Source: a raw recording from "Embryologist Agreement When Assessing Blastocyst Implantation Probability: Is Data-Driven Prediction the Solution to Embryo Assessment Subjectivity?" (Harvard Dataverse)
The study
Embryologists and a computer model graded time-lapse videos of human IVF embryos for implantation probability, and three embryologists gave morphology scores. The collection was made to compare such assessments. There are no treatment or control groups.

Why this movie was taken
It is one recording of many, not chosen for what it shows, and may be uneventful. It films one living human embryo in a round culture microwell of a time-lapse incubator (EmbryoScope-type, inferred). Single panel; grey is label-free transmitted light at one focal plane, with no fluorescent marker. The large ring is the well wall. There are 576 frames, about 15 min apart, from 0.6 to 144.4 h on the instrument's clock (zero inferred to be insemination); frame 100 = 25.4 h, 300 = 75.4 h, 500 = 125.4 h. No stimulus is recorded; insemination method, culture conditions, pixel size, and this embryo's grade and outcome are not given. Video is compressed, shrunk to 360 px, labels blanked, unregistered; out-of-focus structures may be missed. Abrupt whole-field changes are probably instrument or dish handling.

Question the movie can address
What visible changes, if any, does this embryo undergo during the recording, and when?

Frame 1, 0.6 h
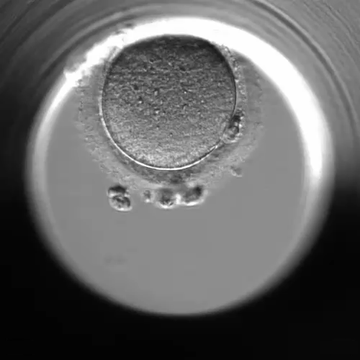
The system is a single human egg, probably inseminated within the past hour, sitting inside its zona pellucida, the glycoprotein coat that sperm must cross (or, in ICSI, that a needle bypasses) and that later holds the blastomeres together. In human zygotes generally, sperm entry sets off calcium oscillations that release cortical granules and restart meiosis II. A second polar body is then extruded, two pronuclei form and later break down, and cleavage begins at about a day. Early divisions run on maternal mRNA and protein until the embryonic genome takes over around the 4- to 8-cell stage, after which compaction and blastocyst formation can follow. With no perturbation applied, the recording asks how far and on what schedule this embryo proceeds.

At present it is one undivided cell, its finely granular ooplasm almost filling the zona, with little perivitelline space and no pronuclei visible, as expected this early. The small lumpy body at the egg's margin is probably the first polar body, possibly fragmented, which would mean that meiosis I is complete; an adhering cumulus cell is the alternative. The rounded cells along the zona's outer edge are probably leftover cumulus or corona cells, which normally nourish the oocyte in the follicle. Fertilization itself cannot yet be confirmed.

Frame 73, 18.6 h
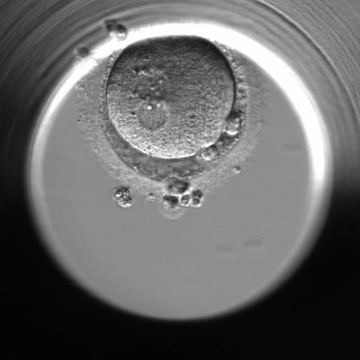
The egg has become a zygote: it has apparently completed meiosis II and assembled two pronuclei, the best evidence yet of normal fertilization. Between 2.6 and 2.9 h the cortex bulges beside the presumed first polar body, and the bulge separates as a second small body. This is probably second polar body extrusion, which in other human zygotes comes at about 3 h [PMC7558907], although a fragment could look similar. Over the same hours the egg draws away from the zona and the perivitelline space opens, probably through fluid loss and cortical contraction.

One pronucleus is distinct by 8.6 h, with a fainter second beside it; by 12.6 h the two lie side by side, off-centre and away from the polar bodies. In human zygotes, microtubules from the sperm-derived centrosome bring the pronuclei together, and the inclusions gathering around them here fit such transport. By 18.6 h the fainter pronucleus has grown and become the clearer one, and bright dots near its border with the other are probably nucleolar precursor bodies, which typically cluster there with chromatin. DNA replication is probably under way or finished, but cannot be seen. Both envelopes appear to persist, so mitosis has not begun.

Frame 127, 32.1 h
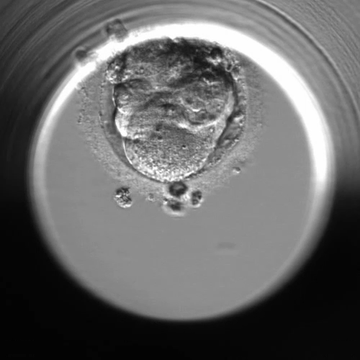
The zygote has finished its pronuclear stage, entered its first mitosis and begun to divide in a disorderly way. Through 28.1 h its two pronuclei stay pressed together, now both clear, which strengthens the case for normal fertilization; nucleolar precursor bodies gather toward their shared border, where chromatin probably collects before the spindle forms.

From about 26 h the cortex pulls away from the zona, mainly on the polar-body side, and by 26.9 h it pushes lobes into the gap, which become a cluster of fragments. This early fragmentation suggests local weakening or uneven contraction of the actomyosin cortex, before any furrow is visible. Both pronuclei are present at 28.1 h and gone at 28.4 h, so their envelopes break down then, freeing the chromosomes for the spindle. The cell then stays smooth and round for about 2 h.

At 30.9 h a cleft cuts in from the perivitelline side, and by 31.9 h two unequal lobes are rounded against each other: the first cytokinesis. A curved outline across the larger lobe hints at another boundary. By 32.1 h the contents have rolled and deep folds cross them, leaving one large granular lobe in view with smaller bulges, which fits further irregular cytokinesis or furrow ruffling. The blastomeres cannot be counted, nor can their nuclei be seen.

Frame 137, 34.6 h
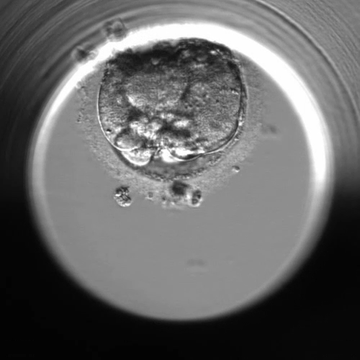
The embryo completes a disorderly first cleavage, apparently reaching about three large blastomeres plus a cluster of anucleate-looking fragments within about 3 h of its first cleft, rather than settling as two equal daughters. After the two lobes of 31.9 h roll and fold, straight boundaries appear between separate masses from 32.1 to 32.9 h. By 33.9 h a rounded cell lies between two larger flanking cells, while fragments fill the gap facing the perivitelline space. The partitions persist, so real cytokinesis now looks more likely than transient furrow ruffling.

Because one cleft made two unequal lobes before a third cell was clear, a very quick second division fits at least as well as a tripolar spindle; an overlapping large fragment could look similar. The distinction matters: in one series, zygotes reaching three cells within 5 h gave usable blastocysts in about 7%, against 0.4% after instant three-way cleavage [PMC11180787], and tripolar mitosis often leaves cells with too few chromosomes [PMC5575028]. Clear bulges beside the fragments change shape until about 33.9 h, probably blebs from a cortex still under uneven actomyosin tension. By 34.6 h the cells have settled against one another and their borders are fainter, consistent with relaxation after mitosis. No nuclei are distinct, so cell number and chromosome content remain unconfirmed.

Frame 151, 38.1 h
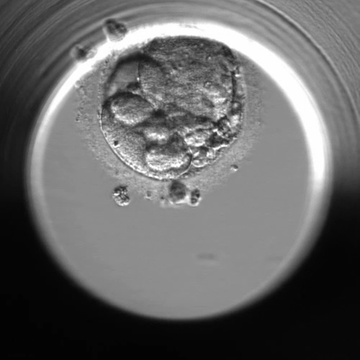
The embryo is still rearranging inside the zona, so the settling I read at 34.6 h as relaxation after mitosis was brief at best. Between 35.1 and 36.4 h the rounded middle blastomere keeps its outline but slides toward the zona, and the blebs beside the fragments give way to a second, oval body. By 38.1 h these lie beside a large granular mass and a cell spread along the zona. The middle cell is therefore moving rather than visibly dividing. The oval body could be a large fragment, a hidden cell moving into view or a product of further cleavage; without visible nuclei, I cannot count true blastomeres.

The contents also shift around: fragments collect on the side below the large mass, a cell occupies part of the former perivitelline gap, and a smooth clear area, either a new gap or a pale lobe, opens on the opposite side. Changing cortical tension and weak adhesion probably drive this, since human blastomeres normally adhere loosely before compaction. The movement slows after about 37 h, with most boundaries persisting.

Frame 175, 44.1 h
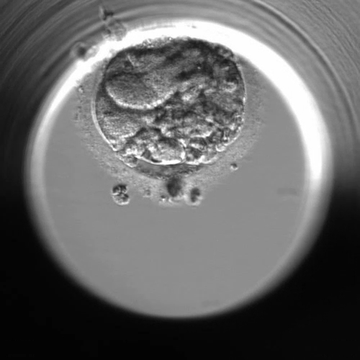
The embryo holds a quiet phase for several hours, then reorganizes abruptly, probably through another disorderly cleavage. From 38.1 to 41.1 h the large blastomere, the cell spread along the zona and the fragment cluster largely keep their places, as expected between divisions. By 42.1 h the large blastomere has a smoother, sharper border against the fragments, possibly cortical stiffening as it enters mitosis. The smooth area against the zona opposite the fragments, ambiguous at 38.1 h, now looks like a membrane-bounded lobe, clearly rounded by 43.1 h.

Between 43.1 and 44.1 h the large blastomere's single outline gives way to a curved lobe and a folded, lumpy region, while fragment-like profiles spread across much of the embryo. The contents also pull back from the zona near the fragments, opening a gap there. Furrowing with renewed cortical fragmentation would fit. The focal plane begins to shift at about the same time, since debris outside the zona blurs, so some of these profiles may only have come into view. Without visible nuclei, cell number remains uncertain.

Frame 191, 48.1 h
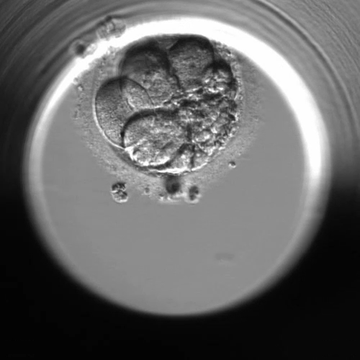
The embryo completes the burst of cleavage that was under way at 44.1 h and settles into about four large blastomeres beside a mass of fragments. The change is fast at first: by 44.9 h the folded region has given way to smooth, rounded cells, one of them freshly bulging against the zona. This roundness fits high cortical tension during or just after cytokinesis and favours real division. The focal plane was still shifting until about 45.4 h, however, so hidden cells probably also came into view and the number of divisions is uncertain.

Between 45.4 and 46.1 h the cells slide and reshape. The lower cell broadens into an oval, and the cell along the zona takes up a crescent position, partly overlapping its central neighbour. A fourth cell emerges at the top by 46.9 h and is clearly bounded by 48.1 h. From then on most borders persist, suggesting a new interphase.

The fragments now collect mainly on one side, probably pushed there as the blastomeres rearranged. Without distinct nuclei, the count and chromosome content remain uncertain.

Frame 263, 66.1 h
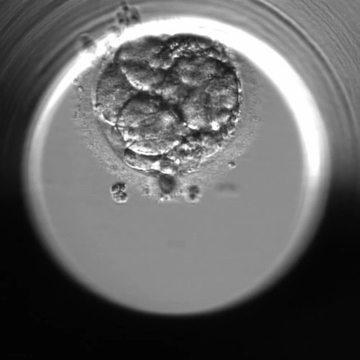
The embryo spends about 12 h in a long interphase, then enters another round of cleavage. From 48.1 to 60.1 h the lower blastomere and the crescent-shaped cell against the zona persist, while the two upper cells slide and partly disappear behind or among the fragments. Human four-cell embryos typically pause this long to replicate DNA and grow more dependent on new embryonic transcripts, though neither is visible here.

Between 60.1 and 63.1 h the change is abrupt: a large lobe bulges on the far upper side, a small oval cell appears between the upper and lower cells, and the gap beside the upper cells closes. By 66.1 h the large lobe has given way to several smaller rounded profiles, so division probably continues, perhaps to six to eight cells, though overlap and rotation prevent a count.

The fragment mass now looks thinner and lies more along the rim, probably displaced or hidden; resorption is possible. Individual cells still bulge separately, so compaction is not evident.

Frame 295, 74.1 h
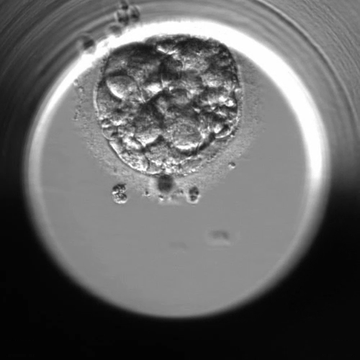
The embryo continues its asynchronous third round of cleavage, and its large lower blastomere now divides, apparently later than its neighbours. That cell keeps a single broad outline through 68.9 h, then rounds into a sharply bounded sphere at 69.1 h, as cells do in mitosis; by 70.1 h two smaller cells lie side by side in its place. The focal plane shifts slightly from about 69.6 h, but both cells remain rounded and sharply bounded at 71.4 h, so true cytokinesis is more likely than refocusing alone. If this is the lower cell that rounded up near 44.9 h, its cycle lasted about 25 h, perhaps because of slow DNA replication or chromosome damage.

Around the same time the cells beside the zona pull inward, briefly opening a gap by 70.1 h that largely refills by 71.4 h. A small body at the lower margin gives way to a larger granular profile, which then spreads along the zona.

By 74.1 h smaller cells, perhaps eight or more, are mixed with fragments, so the earlier apparent thinning was probably displacement, not resorption. Borders have softened since 71.4 h, but cells still bulge separately, so compaction is not established.

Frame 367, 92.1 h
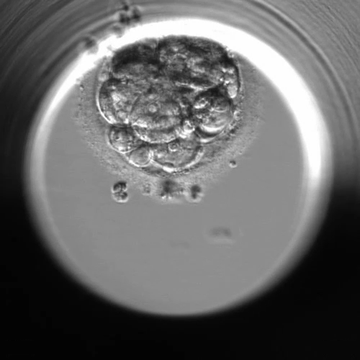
The embryo is probably beginning to compact, but only partly. First, between 74.1 and 80.1 h, its cells round up and separate more clearly. A very broad cell or closely apposed pair in the upper half and another sizeable cell below show that my 74.1 h picture of mostly small cells was incomplete. Further cleavage could contribute, but I cannot trace daughters.

From 83.1 to 89.1 h the central borders fade into a broad, fairly continuous mass, while smaller cells and fragments stay rounded at its edge and perivitelline gaps open. Debris outside the zona stays equally sharp over these hours, so the fading is not a focus effect. In human embryos, compaction at this age depends on actomyosin contractility and E-cadherin adhesion; poorly contractile or abnormal cells and fragments can be left out.

At 92.1 h curved borders reappear, including a large central cell. The focal plane shifts from about 90 h, just as they return, so a different level of the embryo may be in view; compaction is incomplete, but whether it has relaxed is unclear. Small rings in two cells could be vacuoles or nuclear structures. No blastocoel is evident.

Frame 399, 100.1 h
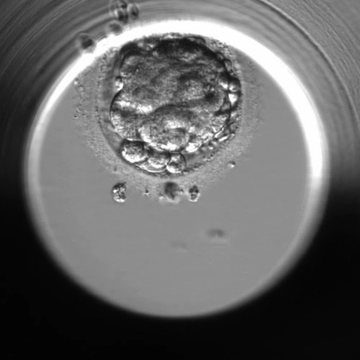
The embryo is probably further compacted by the end of this interval: most blastomeres form one cohesive mass, leaving a fringe of fragments and perhaps small cells outside. It first rearranges. The large central cell is still outlined at 93.4 h, but by 94.9 h a smaller rounded cell and many small bodies lie in that region, fitting division with further fragmentation, or displacement.

From 96.1 to 98.9 h the notches between cells flatten, the outline rounds off, and a gap widens between the mass and the zona. The focal plane also returns to its earlier level at about 97 to 98 h, so part of this sudden smoothing is optical. Compared with 89.1 h, at a similar level, the mass is rounder and less notched, so compaction has probably advanced; the separate cells seen from 90 to 97 h need not mean that it had reversed. Cortical actomyosin tension and cadherin adhesion probably drive it, as in other human embryos. Three rounded bodies stay outside at the lower margin, with smaller ones along the flank, perhaps because they adhere or contract poorly. The pale lower cell shrinks from view by 98.9 h, perhaps incorporated or out of focus.

At 100.1 h a curved crease still divides the mass, so the morula is incompletely smoothed, with no clear blastocoel.

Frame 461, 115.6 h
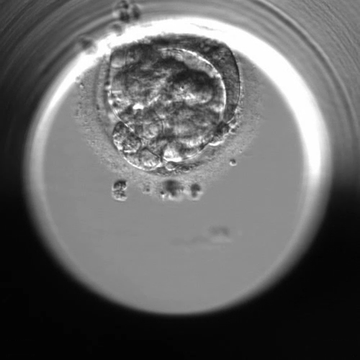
The embryo compacts again and is probably now starting to cavitate, the step from morula to early blastocyst. It first loses the cohesion I called convincing at 100.1 h: by 102.6 h rounded cells are outlined again, and by 105.4 h the mass is made of smaller, lumpy profiles. That fits a round of division in which cells round up and loosen their contacts, though I cannot trace daughters.

By 107.9 h inner borders have blurred and cells flatten along one flank. By 110.4 h the outline is smoother, and by 113.1 h a taut outer border reaches the zona where fragments had collected. A sharp inner line there becomes, by 115.6 h, a long arc separating the inner mass from a peripheral crescent.

The arc probably bounds a young blastocoel or a stretched outer cell beside one. In other embryos, trophectoderm pumps sodium inward and water follows, behind tight junctions. Several rounded bodies remain excluded at the lower margin. Inner cell mass and trophectoderm cannot yet be distinguished.

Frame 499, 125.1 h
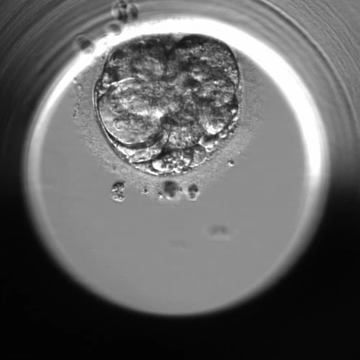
The embryo is now cavitating, but the young blastocoel does not expand steadily. From 115.6 to 118.9 h, the space inside the arc opens into a broad, smooth compartment with cells heaped on the opposite side, while the granular crescent outside thins. This makes the crescent more likely a stretched outer cell, probably early trophectoderm, and the arc its inner, cavity-facing border.

The smooth compartment is lost between 119.6 and 119.9 h, and by 120.4 h cells fill the region and the crescent is thicker. Debris outside the zona does not change focus at that moment, so this is a real event: leakage through immature junctions, or cell division within the wall, could collapse the cavity. The outer outline draws in only slightly, so rotation of the embryo remains possible. A smaller arc returns by 121.9 h, and a clear crescent opens on the opposite flank from 123.1 to 123.6 h.

By 124.6 h a rounded, smooth-edged compartment presses toward the zona on that flank. At 125.1 h its contents look granular, so a swollen cell or cell group is more likely than a simple fluid pocket. Excluded bodies persist along the lower margin. No inner cell mass is distinct.

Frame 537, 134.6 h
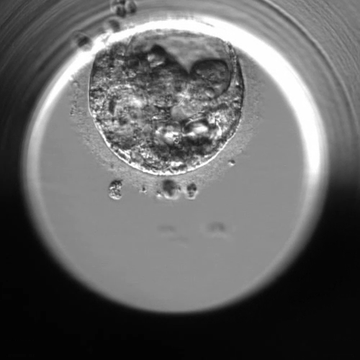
The embryo now holds a more convincing blastocoel, after one more cycle of filling and apparent collapse. By 125.9 h a clear crescent-shaped space opens beside a rounded cell mass, and it widens within a thin outer wall until about 129.1 h. It is almost gone by 129.9 h, within an hour. The focal plane is steady, so refocusing does not explain the loss; the outer outline hardly shrinks, so leakage into the perivitelline space, redistribution between pockets or rotation could.

From 130.4 h another cavity, bounded by a thin wall, opens at the upper side and persists, enlarging through 134.6 h with rounded cell mounds protruding into it. From about 133 h the whole embryo also begins to widen, by about 3% by 134.6 h, pressing on the zona, and the bodies along the lower margin become a thin granular layer against it. Probably ion-driven water entry now outpaces leakage as trophectoderm junctions seal. Either mound could include inner cell mass, but neither can be identified as such.

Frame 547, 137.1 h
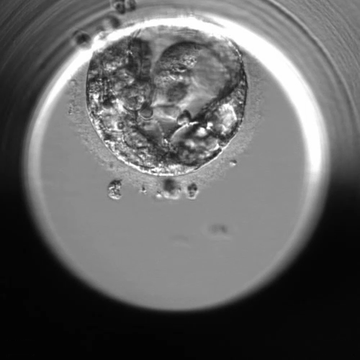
The embryo is inflating a fluid compartment inside one of its cell mounds, strong evidence of real blastocoel formation. Between 134.6 and 135.4 h the mound nearer the thin wall swells into the clear space above it. By 135.9 h it resolves into a thin-walled vesicle, with granular cells on its inner side and a clear crescent beyond them that is wider by 136.4 h. This asymmetry fits fluid collecting behind a sealed, stretching trophectoderm; the inner cells could include inner cell mass, but are unidentified.

The mound grows into the overlying space, so the embryo probably holds more than one fluid pocket at this stage.

Between 136.6 and 137.1 h the embryo rearranges abruptly: the clustered cells lose their outlines, the smooth region broadens, and a wedge-shaped gap opens below it. Pockets may be merging; rotation could contribute, but debris outside stays almost as sharp until about 137.1 h, so refocusing explains little of it. The embryo and zona widen by roughly another 4%, continuing the swelling that began near 133 h, although many cells and fragments are still packed around the cavity.

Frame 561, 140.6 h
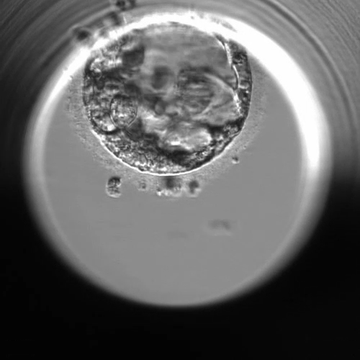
The embryo is now merging and inflating its fluid pockets into one larger blastocoel. Around 137.6–138.4 h the wedge-shaped gap becomes part of a broad clear space framed by cells, supporting real cavitation rather than rotation alone. The focal plane shifts from about 137.4 to 139.6 h, so some new borders may only have come into view. A sharp partition crosses the lower part of the space at 138.9–139.4 h, probably the edge of a stretched cell or the wall between two pockets. By 140.1 h it is no longer distinct, and the upper space widens, with rounded cell lobes still projecting into it or lying across it.

By 140.6 h a thin, taut border separates the cavity from a granular crescent against the zona. This is probably stretched trophectoderm squeezing excluded fragments outward, as ion-driven water entry raises pressure. Whole-embryo swelling continues after a pause near 137–139 h, and the embryo is roughly 4% wider than at 137.1 h. The large rounded cell low in the embryo is still clear at 139.9 h, then becomes a flatter, bright oval nearer the cavity by 140.6 h. The projecting lobes could include inner cell mass, but no compact one is identifiable.

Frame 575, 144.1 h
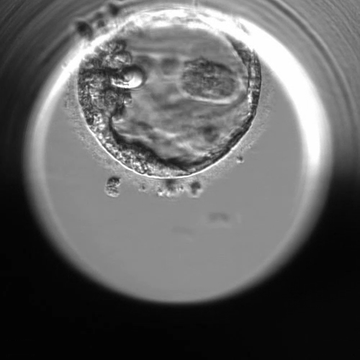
The embryo is now expanding its blastocoel quickly: it becomes about 8% wider between 140.6 and 144.1 h, and the granular crescent against the zona thins into a narrow, segmented band. The band is probably stretched trophectoderm and squeezed fragments, as water entry outpaces leakage.

The large lower cell mass rounds up again as a bright oval from 141.1 h and broadens. It persists through about 143.1 h but is gone by 143.6 h, leaving a broad, faintly folded surface. Debris outside stays equally sharp, so the focal plane did not change; the mass may have flattened into the wall, collapsed if it was a vesicle, or moved out of the plane.

A granular body near the thinned wall is rounded at 141.1 h and becomes a larger, clearly bordered oval by 144.1 h. It is now the best candidate for inner cell mass, though a large excluded cell is possible and the heaped cells opposite are an alternative. There, smooth vesicles swell from the heap, probably blebs or vacuolated cells. As recording nears its end, the embryo is a late, expanding blastocyst still inside its zona.

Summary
A preimplantation embryo first divides without growing, using maternal stores and then its own genome. Adhesion and cortical tension later compact its cells, and trophectoderm pumps ions so that water fills a sealed blastocoel. Here, a single egg probably extrudes its second polar body at 2.6–2.9 h and shows two pronuclei by 8.6 h. Its cortex fragments by 26.9 h, before both pronuclei vanish between 28.1 and 28.4 h. First cleavage is disorderly: a cleft at 30.9 h makes two unequal lobes, and about three large cells plus fragments are present by 33.9 h. Further division gives about four large cells by 48.1 h, followed by roughly 12 h of relative quiet and asynchronous cleavage to perhaps eight or more cells by 74.1 h. The embryo partly compacts around 83–89 h, is a cohesive mass again at 98.9 h, loosens by 105.4 h and smooths once more by 113.1 h. Probable cavities form from about 115.6 h but are lost near 119.8 h and again by 129.9 h. A cavity persists from 130.4 h, the embryo widens from about 133 h, and it ends at 144.1 h as an expanding blastocyst within a stretched zona.

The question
The movie answers the question partly. The broad sequence and approximate times are clear: one cell at 0.6 h, an unequal, heavily fragmented embryo at 38.1 h, many small cells at 74.1 h, a mass with rounded compartments but no convincing blastocoel at 125.1 h, and a large cavity at 144.1 h. Pronuclear loss and the first cleft are timed to within about 15 minutes, and steady swelling starts near 133 h, pauses around 137–139 h and then quickens. Exact cell counts, division parentage, chromosome content and the first moment of cavitation remain unresolved, because cells overlap in one focal plane and may rotate. That plane also shifts several times, notably at about 43–45, 90–98, 114–122 and 137–139 h, so changes seen then are less certain. A compact inner cell mass is likely but unproven, hatching is not seen, and implantation potential cannot be judged.

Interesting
First, a blastocyst forms despite apparent cleavage to three cells within about 3 h and heavy fragmentation. In one series such fast cleavage still gave some usable blastocysts, unlike almost all instant three-way cleavages [PMC11180787], which fits the two-lobed first cleft here. Viable cells may compensate while faulty material is left out; cells excluded from other human blastocysts often lacked chromosomes [PMC5575028]. I am fairly sure of the disorder, but exclusion of aneuploid cells here is a guess. Live chromatin imaging, then single-cell sequencing of the excluded bodies, trophectoderm and inner cells, could test it.

Second, the embryo compacts, loosens and compacts again between 98.9 and 113 h. Mitotic rounding may loosen contacts, or actomyosin tension and adhesion may be unstable. I am fairly sure this cycle is real, because focus was nearly steady; the apparent loosening at 90–97 h coincides with a focus shift and may not be. Three-dimensional imaging of chromatin, E-cadherin and myosin would show whether loosening coincides with division.

Third, fluid spaces vanish near 119.8 h and by 129.9 h, each in under an hour and without refocusing, with little change in overall size. Swelling of roughly 20% in width then follows from about 133 to 144.1 h. This could reflect leaky junctions that later seal, pockets that merge, or rotation; my confidence is low to moderate. Volumetric imaging with a membrane-impermeant tracer and ZO-1 labelling could separate these.

